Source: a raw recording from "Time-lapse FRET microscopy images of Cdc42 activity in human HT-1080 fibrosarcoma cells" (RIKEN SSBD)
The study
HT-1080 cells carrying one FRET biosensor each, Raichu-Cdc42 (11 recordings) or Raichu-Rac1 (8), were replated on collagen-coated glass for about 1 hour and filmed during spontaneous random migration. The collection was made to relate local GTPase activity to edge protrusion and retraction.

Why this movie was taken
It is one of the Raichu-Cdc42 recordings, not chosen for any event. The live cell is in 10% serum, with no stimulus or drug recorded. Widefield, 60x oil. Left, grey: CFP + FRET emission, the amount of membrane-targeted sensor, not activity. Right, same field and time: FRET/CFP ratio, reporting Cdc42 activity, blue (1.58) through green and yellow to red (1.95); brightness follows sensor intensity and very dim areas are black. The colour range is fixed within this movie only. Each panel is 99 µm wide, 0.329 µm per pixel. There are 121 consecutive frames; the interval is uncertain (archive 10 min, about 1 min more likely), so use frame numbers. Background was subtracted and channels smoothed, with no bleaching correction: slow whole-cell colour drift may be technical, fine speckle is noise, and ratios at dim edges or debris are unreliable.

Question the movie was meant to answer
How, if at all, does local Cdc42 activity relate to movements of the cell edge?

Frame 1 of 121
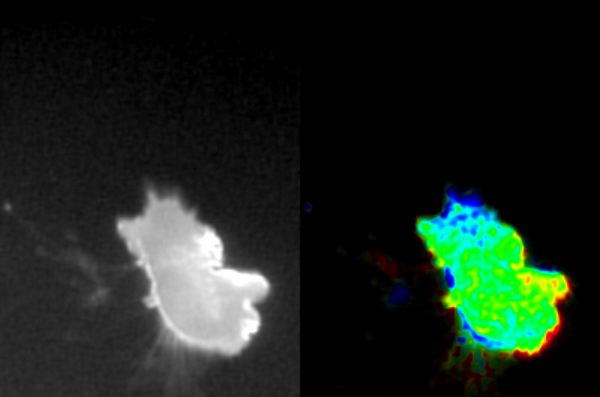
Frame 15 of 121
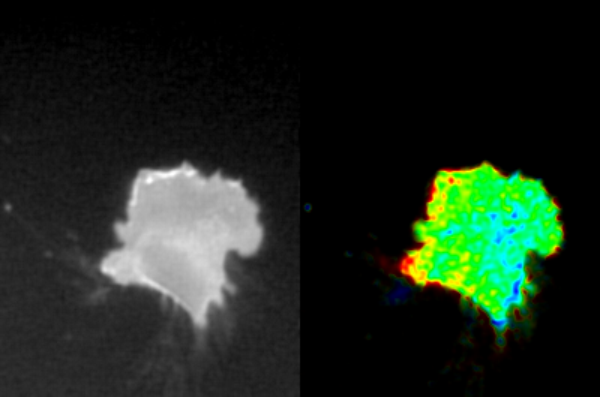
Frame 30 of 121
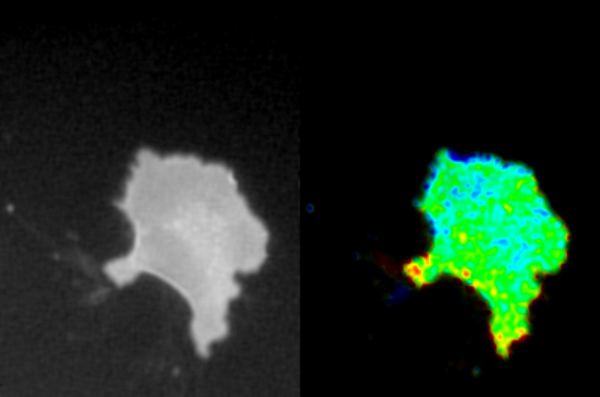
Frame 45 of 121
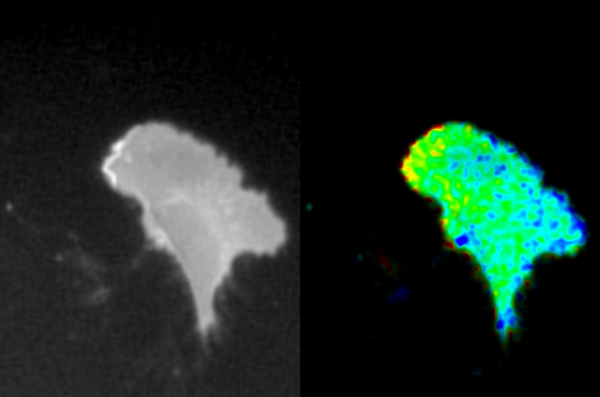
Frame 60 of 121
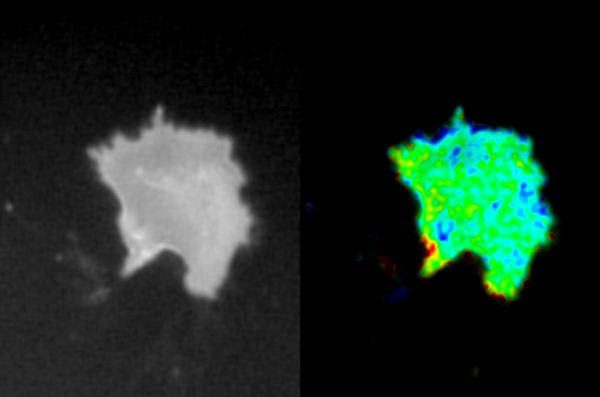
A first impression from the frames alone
One smooth margin beside the probable nucleus appears to stay non-protrusive through the polarity changes. Seen: a smooth, often sensor-bright margin is present on the lower-left side in 1-7. It is an arch between left lobe and tail in 11-35, a straight side in 38-45, an arch again in 49-73, a straight side in 76-97 and the curved rear in 100-121. A dim oval lies against it in many frames (for example 7, 15, 38, 79, 118). Parts of its ends do form the left lobe, but its middle does not visibly become a front. Its Cdc42 ratio changes from patchily high (28-35) to low (late), so Cdc42 level does not explain its persistence. Inference: a lasting actomyosin cable or nuclear position may provide an axis underlying the apparently random fronts. Nuclear identity and continuity of the same membrane are not proven.

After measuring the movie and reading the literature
Nucleus-facing edge stays mostly quiet as a rear
In one of four crawling cancer cells examined, the edge just below the probable nucleus hardly pushed outward during 121 frames, but the edge beside it briefly did, part of the late smooth edge was newly formed, and quiet rear edges of this kind are already described in other fibroblasts.

What could not be tested comes first: the movie has no nuclear, actin or myosin label and no perturbation, so neither a cable nor a nuclear cause can be shown, and the tracking could not prove that one stretch of edge lasts through the movie.

The cell crawls up and left throughout, and a dim oval, probably the nucleus, lies against its lower-left edge. The quietest arc, just below the oval, advances only 1.2-1.3 um in total while the front gains 58-59 um, whichever of three outlines is used. Arcs about the cell centre and moving markers agree, with a least-to-most ratio of 0.05.

This was found in one of four cells. In the other three, protrusion visits every side (ratios 0.31-0.55) and the cells wander (net/path 0.15-0.38 against 0.77). So cell05's fronts are not random, and the quiet arc lies roughly behind them. The source paper already separates cells with confined protrusion, which migrate persistently, from cells in which it travels around the edge.

Two parts of the observation fail. Between frames 40 and 56 a lamella grew from the upper half of the supposed quiet margin, directly beside the oval, with a rise in Cdc42 ratio, and then withdrew. And the late smooth rear is partly new: a bright line inside the cell at lower right became the edge after the sheet outside it retracted.

Does the nucleus matter? At the same angle from the direction of travel, the nuclear side shows about half the gross advance of its mirror side (0.068 v 0.134 um per frame, 7 of 8 blocks). But net displacement is equal, and agreement drops to 4 or 5 of 8 blocks with a longer step or direction window. This is a weak correlation in one cell; nuclear position may follow polarity.

The slow Cdc42 change, from relatively high to low, does not track the quietness, though these ratios come from display colour. The quiet arc is unlikely to be made by segmentation or averaging. The bright line could be: widefield adds up thickness, so a fold or slope would look the same. In the first episode the line was not shown to stay in place.

Straight or concave non-protruding stretches that define the axis, with the nucleus slightly rearward, are known in spreading fibroblasts (PMC7463699). This is a new case of a known kind. What remains is the detailed account in one HT-1080 cell.

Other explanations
(a) Specific persistent actomyosin cable that fixes the axis, about 10%. For: thin bright line, smooth straight or concave edge, line inside the cell before the sheet outside it retracts (1 episode). Against: protrusion past it in frames 40-56; in frames 58-62 only one ridge is found, moved outward to 9-12 um, not an unmoved line; a membrane fold or thickness step in widefield would also be bright.
(b) Nuclear position itself blocks protrusion, about 7% as main cause. For: less gross advance on the nuclear side. Against: net displacement equal to mirror side, sensitivity to step and window, lamella forming beside the oval. The nucleus may be at the rear because of polarity.
(c) Segmentation, projection or hand-marking artefact, under 5% for the quiet arc: stable at three thresholds, sector and marker methods agree and find protrusion elsewhere, 6 px nuclear jitter keeps the nuclear/mirror order (0.08-0.09 v 0.13-0.16).
(d) Steady Cdc42 level sets it: not supported, since the margin is relatively high and later low while mostly quiet; but Cdc42 was high in the one clear protrusion there.

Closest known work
PMC7463699 (opened), the nearest. Spontaneously polarising Rat2 fibroblasts. Same: straight or concave non-protruding stretches define the front-rear axis; one stable quiescent region gives a crescent shape; nucleus slightly rearward; peripheral stress fibres underlie sides and rear. Differs: spreading cells on fibronectin, FAK/Rack1 knock-down, no Cdc42 sensor. Left as new: only the frame-by-frame account in one HT-1080 cell, including a temporary protrusion beside the probable nucleus and the internal line that became edge.
PMC4669460 (opened). Same cell line and probably the same data: restricted v propagating protrusion. Differs: no nucleus or named quiet margin in the passages read.
PMC10881163 (opened, passages). Keratinocytes: stable trailing edge needing Cdc42, ectopic rear protrusions on depletion. Differs: Cdc42 high at the rear there; low late here.
PMC8595366 (abstract only). Rear of strongly polarised neutrophil-like cells refractory to new inputs, through myosin II.
PMC7380942 (abstract only). RhoA-ROCK prevails at the rear; Rac/Rho oscillations at the front.

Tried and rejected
Elastic and equidistant marker tracking as proof of one lasting membrane stretch: they disagree and markers slide. Band-averaged sensor brightness: no enrichment. Advance by nuclear distance within angle classes: expected direction but not clean. Mirror-side test: varied over step, arc width, direction window and excluded early frames; gross advance always lower on the nuclear side, but block agreement falls to 4/8 and 5/8 in two settings and net displacement does not differ. Line-persistence test on four rays through the frames 40-60 lamella: two ridges at frame 50, one outward ridge by frames 58-62, so persistence not shown. Frame differences show no evident splice; saturation is limited to bright edges (727 pixels in frame 1, 0-5 in four later frames checked). Two searches for rear myosin-bundle papers recalled from memory did not return them; not cited.

